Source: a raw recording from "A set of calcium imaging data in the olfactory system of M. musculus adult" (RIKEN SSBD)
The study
In vivo two-photon GCaMP imaging at several stages of the adult mouse olfactory system (sensory neurons, their axon terminals, mitral/tufted cells), comparing activity during nasal airflow and during odors at several dilutions.

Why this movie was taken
It is one recording of many, not chosen for what it shows. A living, tracheotomized mouse expresses the calcium sensor GCaMP3 in olfactory bulb mitral/tufted cells (dendrites in glomeruli, inferred). Odor: octylamine 1:100 (inferred from the file label) for 12 s; onset about 55 s is inferred from signal timing in sampled trials of the series, not recorded, so the end would be about 67 s. Artificial sniffing, one cycle per 0.6 s (inferred). Both panels show the same 378 x 24 µm strip, 0.66 µm per displayed pixel. Top: fluorescence, gray. Bottom: dF/F against the 48-53 s mean; black no change, red +30%, yellow +80%, white +150% or more, blue -25%, cyan -50%; 4 µm blur, detector offset not subtracted. 286 frames, 0.098 s apart, each the mean of 3 scans, cover 48.0-75.8 s of an 81 s recording. No motion or bleaching correction; the narrow strip shows only part of any structure.

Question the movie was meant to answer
Does mitral/tufted calcium signal change around the odor period under artificial sniffing, and if so where, when and how?

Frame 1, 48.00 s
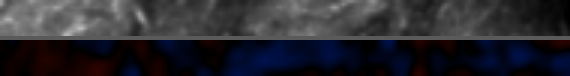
Mitral and tufted cells, the output neurons of the olfactory bulb, are probably seen here through their apical dendritic tufts, which branch inside glomeruli. In the mouse, each glomerulus collects axons from sensory neurons that express one odorant receptor. Those axons release glutamate onto the tufts, while periglomerular and short-axon cells restrain both sides through GABA and dopamine. Calcium entering through voltage-gated channels and NMDA receptors brightens GCaMP3, so the sensor follows excitation with a lag of a few tenths of a second, and a fall below baseline can report suppression of ongoing firing. Because the mouse breathes through a tracheal tube, artificial sniffs set nasal airflow, which can itself drive some sensory neurons mechanically. Octylamine, an amine, should then test which glomeruli are excited, suppressed or left alone.

The network is now in its pre-odor state, about 7 s before the inferred onset. Resting GCaMP3 shows textured, neuropil-like patches of glomerular size, separated by dimmer gaps, with a few bright processes that may be dendrites. Signal sits slightly above the baseline mean in the brightest end patch and slightly below it in the central patch. Such small differences could be spontaneous or sniff-linked activity, noise or slight tissue movement; one frame cannot separate them.

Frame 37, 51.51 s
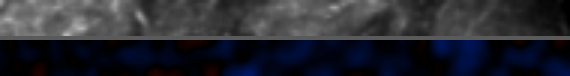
The mitral and tufted tufts remain in their pre-odor state, but two glomeruli already follow the artificial sniffs. Calcium in the central patch and in the dim patch beyond it rises and falls together about every 0.6 s, by roughly 3-4% either side of the mean, while the brightest end patch shows almost none of this rhythm. The central patch often looks slightly below its mean because single moments, such as 48.0 and 51.5 s, can catch the low part of the cycle.

Airflow alone probably drives this. In other work, airflow entrains olfactory sensory neurons partly through mechanosensation, and mitral and tufted cells lock to the sniff without odor [PMC7378796]; traces of odor in the air could do the same. The swings are confined to certain tufts and the tissue hardly moves, so motion is a poor explanation. GCaMP3's slow decay blunts the swings but does not hide them. No glomerulus shows a lasting rise or fall.

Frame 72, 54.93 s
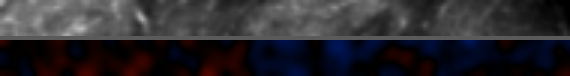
The mitral and tufted tufts are still essentially at their pre-odor level, just before the inferred onset, and no glomerulus has begun a sustained response. The central patch and the dim patch beyond it keep pulsing at the sniff rate, by about 3-4% either side of the mean. The faint rise near 54.2 s, about +2-5% in these patches, is one of these pulses, and by 54.9 s both patches are low again. The brightest end patch stays within about 2% of baseline.

Airflow-sensitive sensory axons are the likely common drive, since two separate glomeruli share the rhythm while the end patch largely lacks it. A focus shift would not favour particular tufts in this way. Individual pulses vary in size, from noise or uneven drive. The thin bright process beside the end patch sits some 4-8% high from about 53.8 s, which is small enough for slight movement of a sharp structure to explain.

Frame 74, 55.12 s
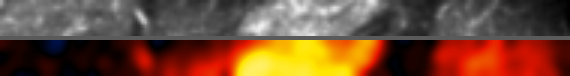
Mitral and tufted cells serving the central glomerulus are now strongly excited. Their tuft calcium goes from slightly below baseline to about +25-30% in one frame, and to about +80% across most of the patch by 55.12 s. The dim patch beyond it barely rises at first, then reaches roughly 30-45% in its core. This lag of about 0.1 s could reflect weaker or later sensory input, or a smaller signal taking longer to emerge from noise.

So steep a rise throughout one tuft region suggests synchronous glutamate release from its sensory axons, probably amplified by coupling among the sister cells. The thin bright process rises at the same time, to about +20%, although the end patch it borders stays near baseline, so its drive is probably separate. The gap between the responders also stays near baseline, which argues against a general focus shift. The weak rise in the adjoining patch is strongest beside the central one, so it may include out-of-focus light.

The timing fits octylamine arrival, but onset was itself inferred from signals. The preceding sniffs moved these tufts by only a few percent, so ordinary airflow is a poor explanation.

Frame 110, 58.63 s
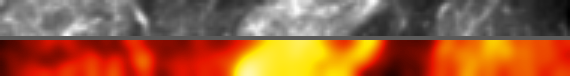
The glomerular tufts have split into two response types: a fast peak that partly adapts, and a slow build-up. The strong responders also pulse with each 0.6 s sniff, by about 15% either side of their mean, several times the pre-odor swing. The central glomerulus reaches about +145% at its peaks near 55.9 s; averaged over the sniff, it sinks from about +140% to +115% by 58.3 s. The dim patch beyond it starts near +80% and settles near +70%, swinging between about +50 and +90%. The lower values at 58.6 s catch a trough. Each inhalation probably delivers a fresh pulse of octylamine, which sensory axons pass on as a burst of glutamate. Sensory adaptation, depression of axon terminals and GABAergic or dopaminergic feedback could all contribute to the slower decline.

The adjoining patch rises to about +50% and falls back to about +25-30%. It pulses with the sniff too, most strongly near the central border, so weak responses of its own and out-of-focus light are both possible. The thin process holds near +40%.

The end patch, silent at first, climbs over three seconds to about +15-26%. Its small pulse, about 2% either side, peaks roughly 0.2-0.25 s after the central one. Late recruitment through weaker sensory input or local circuits is plausible.

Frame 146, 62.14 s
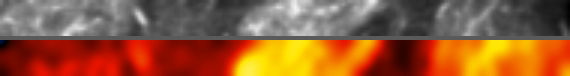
Mitral and tufted tufts have entered a slow, glomerulus-specific phase while each sniff still drives a calcium pulse. The central glomerulus eases from about +115% to +92% averaged over the 0.6 s cycle, still swinging between roughly +70 and +110%. Its side facing the dim patch is lower by about a third and declines in step with the rest. The dim patch beyond holds its cycle mean near +70%, swinging between about +50 and +88%, with its strongest signal along a bright process that is probably a dendrite. At 62.1 s both sit near a trough. The adjoining patch falls from about +28% to +20%.

Bleaching should not spare one patch so clearly, so the decay probably reflects local differences in sensory input, terminal depression or inhibition. Repeated odor pulses onto slowly adapting sensory neurons could hold the dim patch up.

The end patch peaks near +26% at about 59.5 s and slips to +16-20%, while the thin process beside it eases only from about +40% to +35%. My "slow build-up" therefore described a delayed, modest response that has already peaked.

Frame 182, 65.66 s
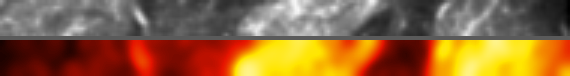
Mitral and tufted tufts in different glomeruli now drift in opposite directions while the inferred odor period continues. The dim patch beyond the central glomerulus climbs gently: averaged over the sniff it goes from about +70% to +85% by 65.5 s, its troughs rising from about +52% to +70% and its peaks from about +87% to +100%. The central glomerulus declines more slowly than before, from about +92% to +84%, and its edge facing the dim patch stays lower. Both keep pulsing with each 0.6 s sniff by about 15-17% either side of the mean, so drive still arrives breath by breath. The end patch falls from about +20% to +12%, although the thin process beside it stays above +30%.

A shared sniff phase or bleaching would not readily produce this divergence, and the stable tuft outlines and low gap argue against a large focus shift. Sensory drive to the dim patch may be building, or slow excitation among its sister cells or release from local inhibition may be boosting it. The end patch is probably losing its weak input or being suppressed by interneurons; lateral inhibition from the active glomeruli is possible but untested.

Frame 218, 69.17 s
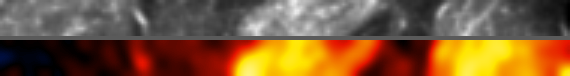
The two strong responders stay active past the inferred odor end near 67 s, but the dim patch stops following the sniffs. Its pulse is about 25% from trough to peak until 66.7 s, shrinks to about 15% by 67.9 s and is only 5-10% by 69 s, while its mean slips only from about +83% to +74%. The central glomerulus keeps pulsing, though less strongly, and its mean falls from about +81% to +67%. The change fits a loss of fresh odor from each inhalation near 67 s, so a much later odor end is unlikely.

Fluorescence of calmodulin-based sensors like GCaMP3 decays at about 1-5 per second [PMC4630588], so sensor decay alone cannot hold the signal this high for two seconds. A drive that no longer depends on each sniff, such as octylamine held in mucus, prolonged sensory firing or slow excitation among sister cells, could sustain it.

The weak responders lose calcium sooner: the adjoining patch drops from about +18% to +10%, and the end patch returns to baseline. A small spot at its far edge lies some 2-4% below baseline from 68 s, little enough for slight drift to explain. The thin process beside it weakens to about +25-30%.

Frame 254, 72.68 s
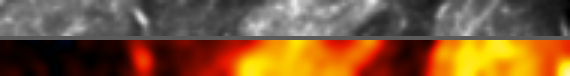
Mitral and tufted tufts in the two strong responders stay active to 72.7 s, nearly six seconds past the inferred odor end, but now mostly as a steady elevation. The dim patch beyond the central glomerulus holds near +70-75% with almost no sniff pulse, less than it showed before odor. The central glomerulus eases from about +70% to +64%, and its pulse shrinks from about 20% to 10% trough to peak, close to its pre-odor size. Calcium unbinding from GCaMP3 should take far less time, so continued calcium entry is more likely.

Odor still carried in the inhaled air should keep pulsing both glomeruli, so the dim patch is more probably held up by octylamine slow to leave the mucus, by sensory axons that go on firing, or by self-sustained excitation among sister cells. The central glomerulus may still receive some residual odor with each breath.

The weak responders do not share this slow decay. The end patch hovers at baseline apart from a tiny deficit at its far edge. The process beside it holds near +30%, consistent with separately driven cells, while the adjoining patch stays near +10-20%, highest at the central border, where out-of-focus light may contribute.

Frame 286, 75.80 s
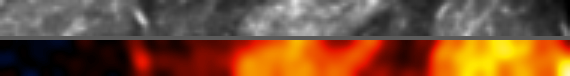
The two strong responders now switch off at different rates. Averaged over the sniff, tuft calcium in the central glomerulus sinks from about +64% to +53% by 75.8 s, with most of the loss before about 75 s, while the dim patch beyond it eases only from about +70% to +66%, staying near +70-75% through its core. The central pulse is down to about its pre-odor size and the dim patch has almost none. Slow GCaMP3 unbinding or bleaching should not spare one glomerulus this way, so excitation is probably fading in one and persisting in the other. If octylamine is slowly clearing, a lower-affinity receptor would lose drive first; stronger inhibition or terminal depression in the central glomerulus could do the same.

The adjoining patch remains near +12-15% and the thin process near +30%. The end patch is at baseline on average; only a small spot at its far edge stays some 2-4% low, which slight drift could produce, so suppression is not shown.

Recording therefore ends before recovery, nearly nine seconds past the inferred odor end. Responses differ between glomeruli in size, onset and duration, but without a clean-air trial, odor cannot be proven as the cause.

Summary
Sensory axons carrying one receptor type excite mitral and tufted tufts inside each glomerulus, while local interneurons restrain them; GCaMP3 reports the resulting calcium with some lag. From 48 to 54.9 s the central glomerulus and the dim patch beyond it, probably a second glomerulus, pulsed with each 0.6 s sniff by about 3-4% either side of the mean, probably through airflow. At about 55.0 s the central glomerulus rose abruptly, peaking near +145% at 55.9 s; averaged over the sniff, it adapted from about +140% to +92% by 62 s. The dim patch followed about 0.1 s later, reached about +80%, dipped to +70% and climbed to +85% by 65.5 s. Both pulsed by about 15-17% either side of the mean. The adjoining patch responded weakly. The brightest end patch rose late, to about +26% at 59.5 s, and was near baseline by 69.2 s. After about 67 s the dim patch lost its pulse within two seconds, yet both strong responders stayed high; by 75.8 s the central glomerulus averaged about +53% and the dim patch +66%. Octylamine held in mucus, prolonged sensory firing or local excitation could sustain this.

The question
Answered for where, when and how; cause remains unproven. Calcium changes around the inferred odor period: 54.93 and 55.12 s bracket the onset, 62.14 s shows graded responses, and 69.17 and 75.80 s show persistence in the two strong responders. Sniff-locking is clear: present before odor, several-fold larger during it, with peaks about 0.1 s earlier in the cycle, and nearly lost in the dim patch soon after 67 s. That loss supports the inferred odor end. Three other octylamine trials of this field, with small differences in position or depth, show the same pattern. Excitation dominates; a deficit of a few percent at one edge does not establish suppression. Different time courses argue against bleaching or a general focus shift as the main cause. Onset was inferred from signals, so the timing match is partly circular and true latency is unknown. Full recovery is not seen, and no clean-air trial was examined.

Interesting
1. The strong responders exchange rank in dF/F: the central glomerulus peaks first and adapts, while the dim patch climbs late and outlasts it. Receptor affinity, terminal depression or inhibition could differ. I am confident in the different time courses, not their cause; the dim patch's low baseline may inflate its dF/F. Image sensory axons and tufts together across dilutions, with odor concentration monitored.

2. After 67 s the dim patch keeps a high steady calcium level without a sniff pulse, while the central pulse fades over about five seconds. Steady drive from odor in mucus, sensory after-firing or recurrent excitation could separate level from rhythm. Confidence is high in the difference, low on cause. Stop airflow just after odor, and image sensory axons as well.

3. The central glomerulus responds unevenly, its side facing the dim patch staying about 20-35% lower from the peak onward. Uneven sensory input, different cells or non-tuft tissue could explain it. Confidence is moderate that it is real, low on cause. Image a full volume with sparsely labelled cells.

4. The thin process brightens with the central glomerulus, well before the neighbouring end patch, and stays near +30% after that patch returns to baseline, so it may belong to a cell driven elsewhere. Its flanks show no matching loss, which argues against sideways movement; a small focus change is not excluded. Confidence is moderate. Trace it in depth, using a calcium-insensitive second fluorophore and repeated trials.

